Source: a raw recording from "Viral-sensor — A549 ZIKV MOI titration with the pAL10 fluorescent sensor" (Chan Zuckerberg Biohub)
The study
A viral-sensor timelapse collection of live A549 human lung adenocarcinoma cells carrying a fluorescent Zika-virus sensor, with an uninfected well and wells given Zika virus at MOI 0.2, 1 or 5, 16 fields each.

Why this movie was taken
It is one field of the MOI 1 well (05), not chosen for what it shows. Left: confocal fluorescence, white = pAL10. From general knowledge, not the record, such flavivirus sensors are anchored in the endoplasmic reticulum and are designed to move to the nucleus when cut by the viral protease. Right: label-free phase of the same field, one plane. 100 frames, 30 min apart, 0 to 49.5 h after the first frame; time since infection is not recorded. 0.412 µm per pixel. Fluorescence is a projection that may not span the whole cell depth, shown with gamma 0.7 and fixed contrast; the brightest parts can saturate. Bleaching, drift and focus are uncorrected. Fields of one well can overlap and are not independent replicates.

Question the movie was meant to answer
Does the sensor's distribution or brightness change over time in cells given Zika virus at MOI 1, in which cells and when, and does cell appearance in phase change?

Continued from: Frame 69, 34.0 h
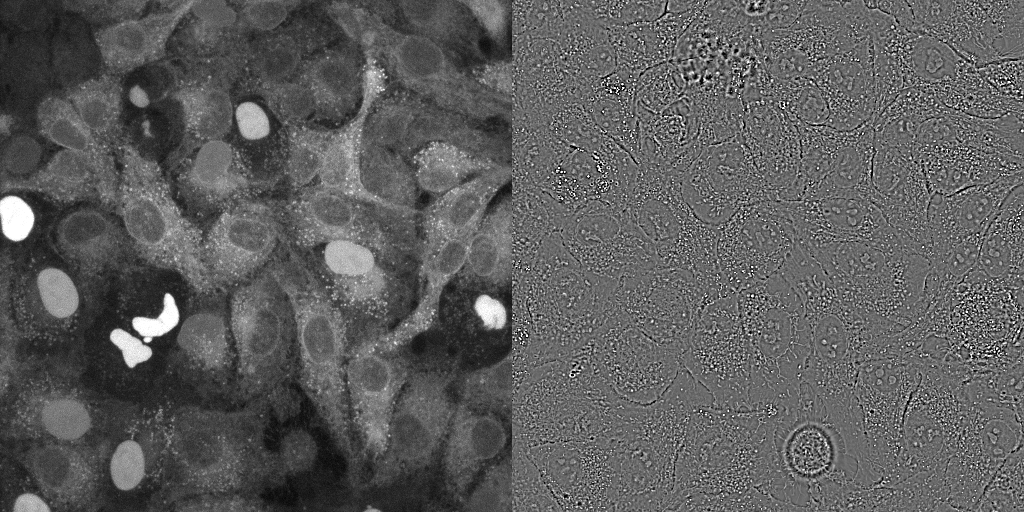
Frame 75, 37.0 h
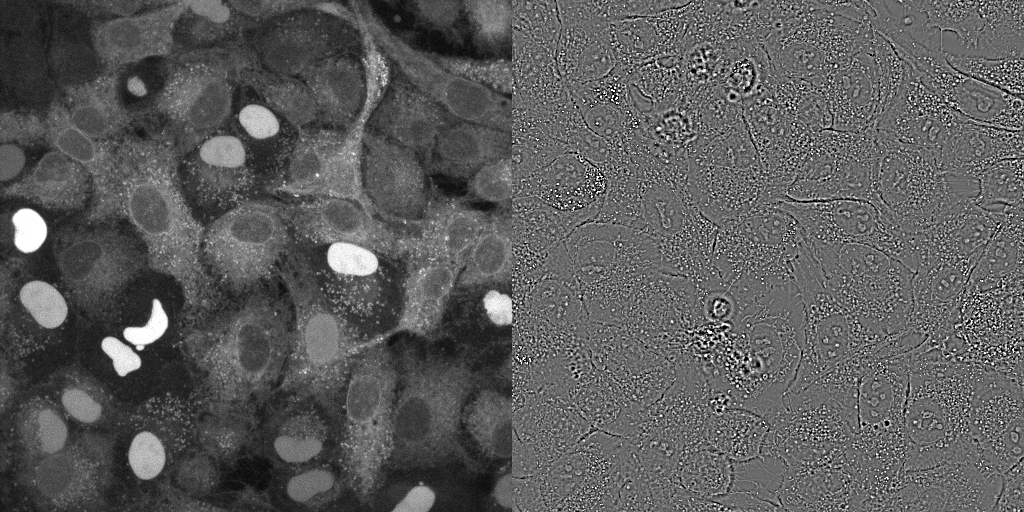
Cutting of pAL10 and cell death both spread over this interval, yet cells with cut sensor still divide. The smooth-nucleus cell in the lower left releases its nuclear signal and contracts around a dark core at 35.0–35.5 h, and by 36.5–37.0 h two daughters carry bright nuclei, repeating the release and probable reimport seen in the mid-left cell. The round lower cell was also in mitosis: it is two bodies at 34.5 h, then paired smooth, bright nuclei. Another lower cell rounds at 36.5 h and has probably split by 37.0 h.

A central strong expresser loses its nuclear rim by about 36.0 h and has a smooth nucleus brighter than its cytoplasm by 37.0 h, so it probably joins the cut cells. One of the two provisional mid-field nuclei brightens clearly by 36.0 h, making a bright pair near the top, and a smooth nucleus also stands out at the top edge.

The other provisional nucleus, beside the bright-lobed daughters, is a uniform oval about twice as bright as its cytoplasm by 35.0 h; by 35.5 h the cell is blebby debris. This resembles apoptosis of a cut cell within about 2 h of its nucleus filling. Near the top, a shrunken-nucleus cell becomes coarse and compact at 36.5–37.0 h as its nuclear signal disappears, consistent with rupture.

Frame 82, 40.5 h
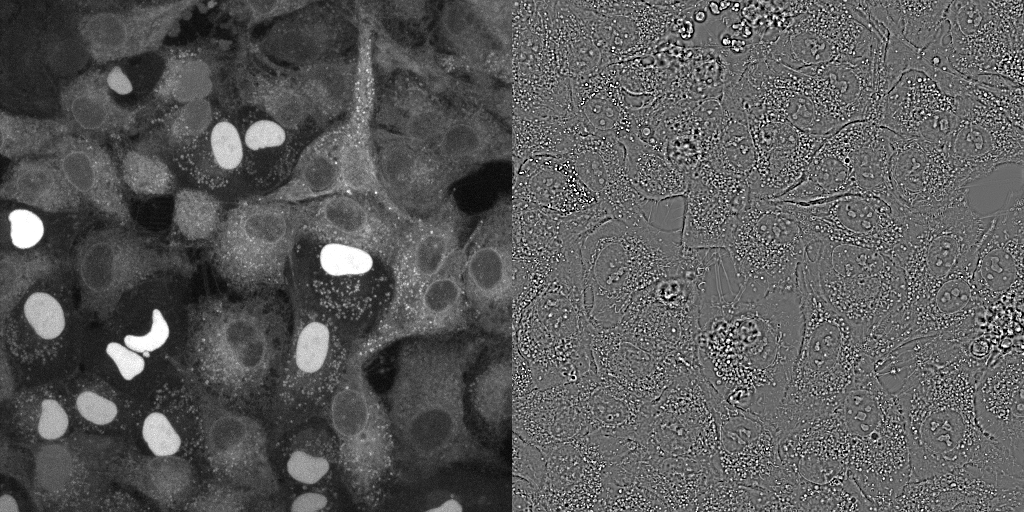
Cutting of pAL10 keeps deepening, infected cells keep dying, and the remaining uncut cells still divide. The central strong expresser's smooth nucleus brightens steadily as its cytoplasm dims to puncta, confirming cleavage there. A lower-left nucleus also turns smooth and brighter than its cytoplasm, a provisional addition.

Left of centre, a cell with a rimmed, darker nucleus at 39.0 h loses that rim and pulls in by 39.5 h, rounds on retraction fibres around dark bars, probably chromosomes, at 40.0 h, and is two bodies by 40.5 h: a rapid mitosis of a largely uncut cell. Near the top, another cell shows a jagged dark core at 38.0 h, then two smooth, pale nuclei by 40.5 h. These are probably daughters, perhaps with early cleavage.

Two cut cells are lost. The top-edge nucleus breaks up at 40.0 h and blebby bodies replace it by 40.5 h, resembling apoptosis. The right-border nucleus disappears between 39.5 and 40.0 h beside coarse, vesicle-like texture, probably rupture, though movement out of view isn't excluded.

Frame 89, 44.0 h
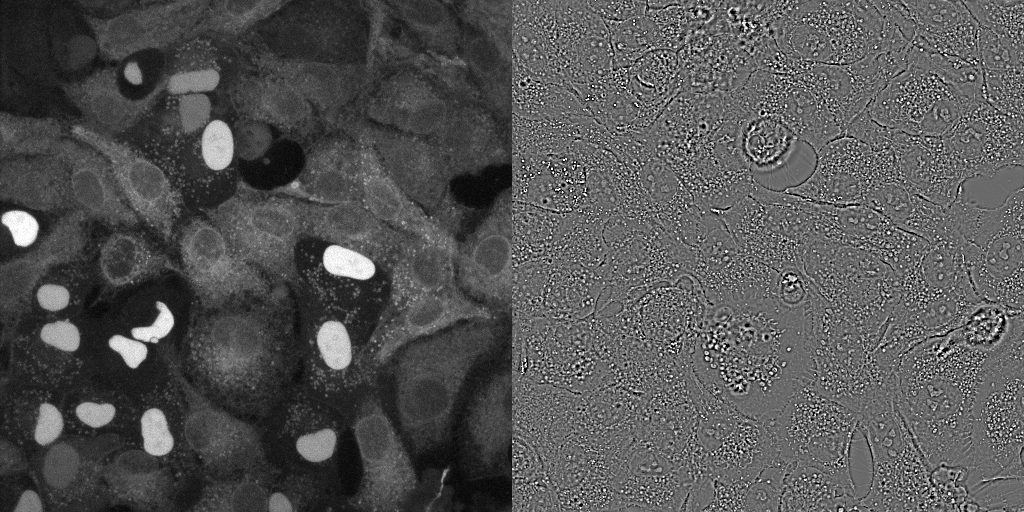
Cells with cut pAL10 are entering mitosis alongside uncut ones, and at least one other has probably died. The left-hand cell with the bright oval nucleus enters mitosis between 41.0 and 41.5 h, when its signal floods the cytoplasm. Two small, faint nuclei form by 43.0 h and brighten steadily to 44.0 h. This gradual filling supports reimport of released fragment after envelope reassembly, though fresh cleavage could contribute. The uncut pair left of centre respreads with rimmed nuclei by 41.5–42.0 h, confirming division.

One of the paired bright nuclei near the top dims slightly by 42.0 h, and at 42.5 h its signal fills the whole cell. By 43.0–44.0 h that cell is round and refractile on retraction fibres in a newly exposed gap. This repeats the release seen in the left-hand cell, so mitosis is the best reading; it hasn't divided by 44.0 h, and failed mitosis or death isn't excluded. Its pallor may come partly from rounding out of the imaged depth. The right-border vesicular cell condenses into a compact, refractile body, favouring death over movement out of view.

The upper pale daughter near the top brightens past its cytoplasm by 43.0 h, strengthening the case for cleavage. Below centre, membrane folds cross an uncut cell's nucleus at 41.0–41.5 h and its outline then turns hazy; overlying ER, focus or early cutting could each explain it.

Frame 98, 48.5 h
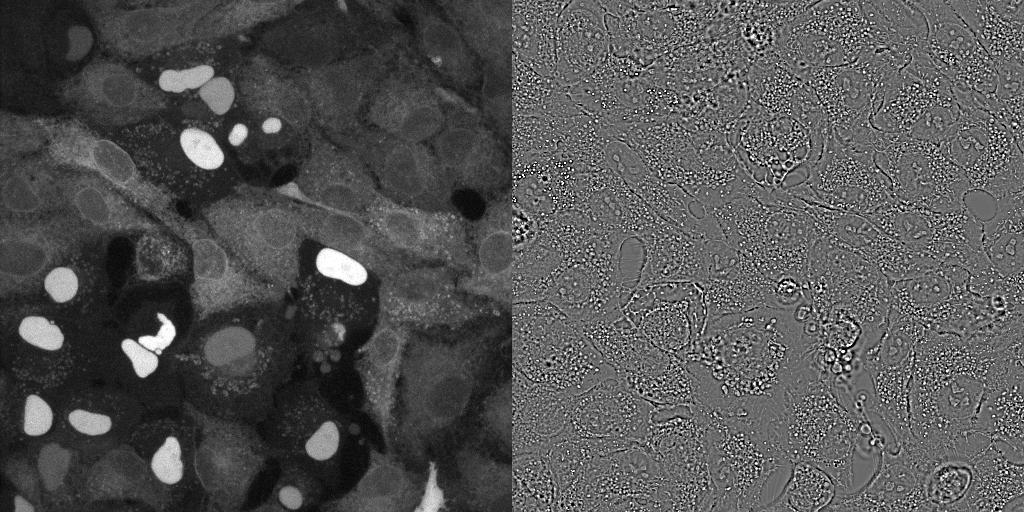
Viral protease cutting, division and death are all still running side by side. Below centre, the hazy cell becomes a clear cut cell: from 45.0 h its nucleus is a smooth oval, and it reaches about twice its cytoplasm's brightness by 48.5 h as the cytoplasm dims to coarse puncta.

The round cell near the top becomes two bodies by 45.0 h, about 2 h after it rounded. A small, bright nucleus fills in one by 46.0 h and in the other by 47.0 h, fitting a slow mitosis with reimport of released pAL10. From 46.0 h large clear vacuoles that exclude pAL10 also spread through the pair, resembling the ER-derived vacuoles known from other Zika infections [PMC6971992], so dividing has not spared these cells from injury. The left-hand daughters' nuclei enlarge and brighten further.

The central cell whose nucleus filled from about 36 h still has an intact bright nucleus at 48.0 h, but by 48.5 h it is blebby fragments, an abrupt, apoptosis-like death some 12 h after cleavage appeared. The small, bright upper-left nucleus vanishes by 46.0 h, probably through rupture. The left-border nucleus disappears by 47.0 h beside a refractile body; death or exit from view remains open.

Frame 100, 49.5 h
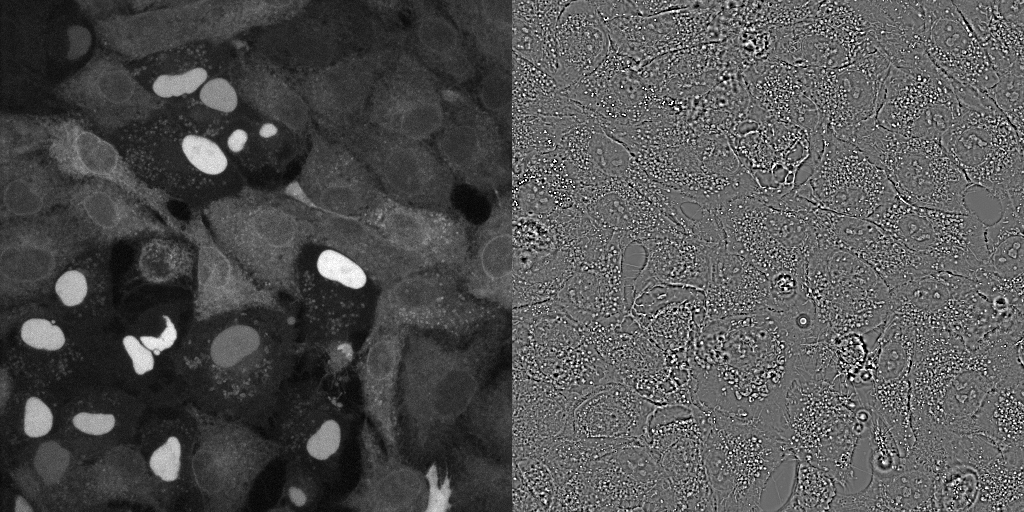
Viral protease cutting adds no clear new cell in this last hour, while the latest deaths progress. The central cell that fragmented at 48.5 h condenses from scattered blebs into a compact, refractile corpse with one bright remnant, fitting late apoptosis. At the left border, a coarse, vesicular body comes further into view without a bright nucleus, which favours death over exit for that cell, though not conclusively.

Near the top, the vacuolated pair holding the small, bright nuclei now shares one angular outline, with clear vacuoles that exclude pAL10 still lining its edge. Both nuclei seem to lie in or against a single cell, so the slow division may have failed at its last step and left a binucleate cell, but the boundary is uncertain. Zika infection disturbs mitosis in neural progenitors [PMC5180086]; whether it did so here is a guess.

The other long-cut nuclei mostly persist, while many neighbours still keep rimmed, darker ones. The movie therefore ends as a mosaic of uncut, cut and dying cells, consistent with unsynchronised infection.

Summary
These A549 cells carry pAL10, probably held in the ER membrane where Zika virus replicates. When viral NS2B-NS3 cuts it, the fluorescent fragment should enter the nucleus. At first nearly all cells keep pAL10 in ER and nuclear rims while the sheet divides and closes its gaps. The first credible cut cell appears at 13.0–13.5 h at the right border. Several scattered cells follow between 14.5 and 18 h, and many more from about 29 to 48.5 h. Within a cell, the nucleus brightens over hours as the cytoplasm dims to puncta, consistent with the ER pool draining. Mitosis temporarily reverses this: the fragment spreads when the envelope opens and returns to daughter nuclei (19.0–21.5, 35.0–37.0, 41.0–44.0 and 42.5–47.0 h). Probable deaths begin around 30–33 h, by nuclear rupture with vesicle-filled cytoplasm or by abrupt fragmentation. At 49.5 h uncut, cut and dying cells coexist, as expected if infections are unsynchronised.

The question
Largely answered for distribution. pAL10 clearly moves in a subset of cells, from rimmed, dark nuclei (0.0 h) to bright, smooth ones (17.0, 24.0, 37.0 and 49.5 h), with onsets from 13 h to 45 h. Smooth bright nuclei that persist for hours appear in a second MOI 1 field over a similar period but in none of three uninfected fields, so the change goes with virus. Cytoplasmic puncta do occur without virus. Nuclear brightness rises, but saturation limits measurement; uninfected fields also dim, so part of the general dimming is probably bleaching. Phase changes later and in fewer cells: coarse vesicles, blebbing and refractile corpses from about 28–33 h, while many cut cells still look healthy. Cleavage by Zika protease is the best explanation, but there is no viral marker, the uninfected fields are sparser, and time since infection is unknown.

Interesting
1. Cells with cut sensor divide, and the mid-left daughters keep bright nuclei from 20.5 to 49.5 h. Protease activity need not block mitosis, and division could pass on infection, but one pair near the top took about 2 h to separate and then filled with vacuoles. Division is well supported; inheritance is a guess. Track lineages with a chromosome marker and stain for NS3 and double-stranded RNA.

2. Some cut nuclei become notched or lobed, around a grainy zone beside the nucleus in the top cells, while others stay oval throughout. In other Zika-infected A549 cells, replication vesicles cluster on one side of the nucleus in a vimentin cage [PMC13288479]; such clusters may press on it, or mitosis may misshape it. The shapes are clear, the cause uncertain. Image ER, vimentin, microtubules and viral RNA together, then perturb microtubules.

3. Cut cells die at very different delays and in at least two ways: vacuolation with loss of nuclear signal, or abrupt fragmentation. Fragmentation came about 2 h after the nucleus filled in one cell (35.5 h) and about 12 h in another (48.5 h), whereas the mid-left lineage survives more than 30 h. Viral load or cell state could select the route. Confidence is moderate, because death is inferred from shape. Add caspase and membrane-permeability reporters, with caspase inhibition and uninfected controls.

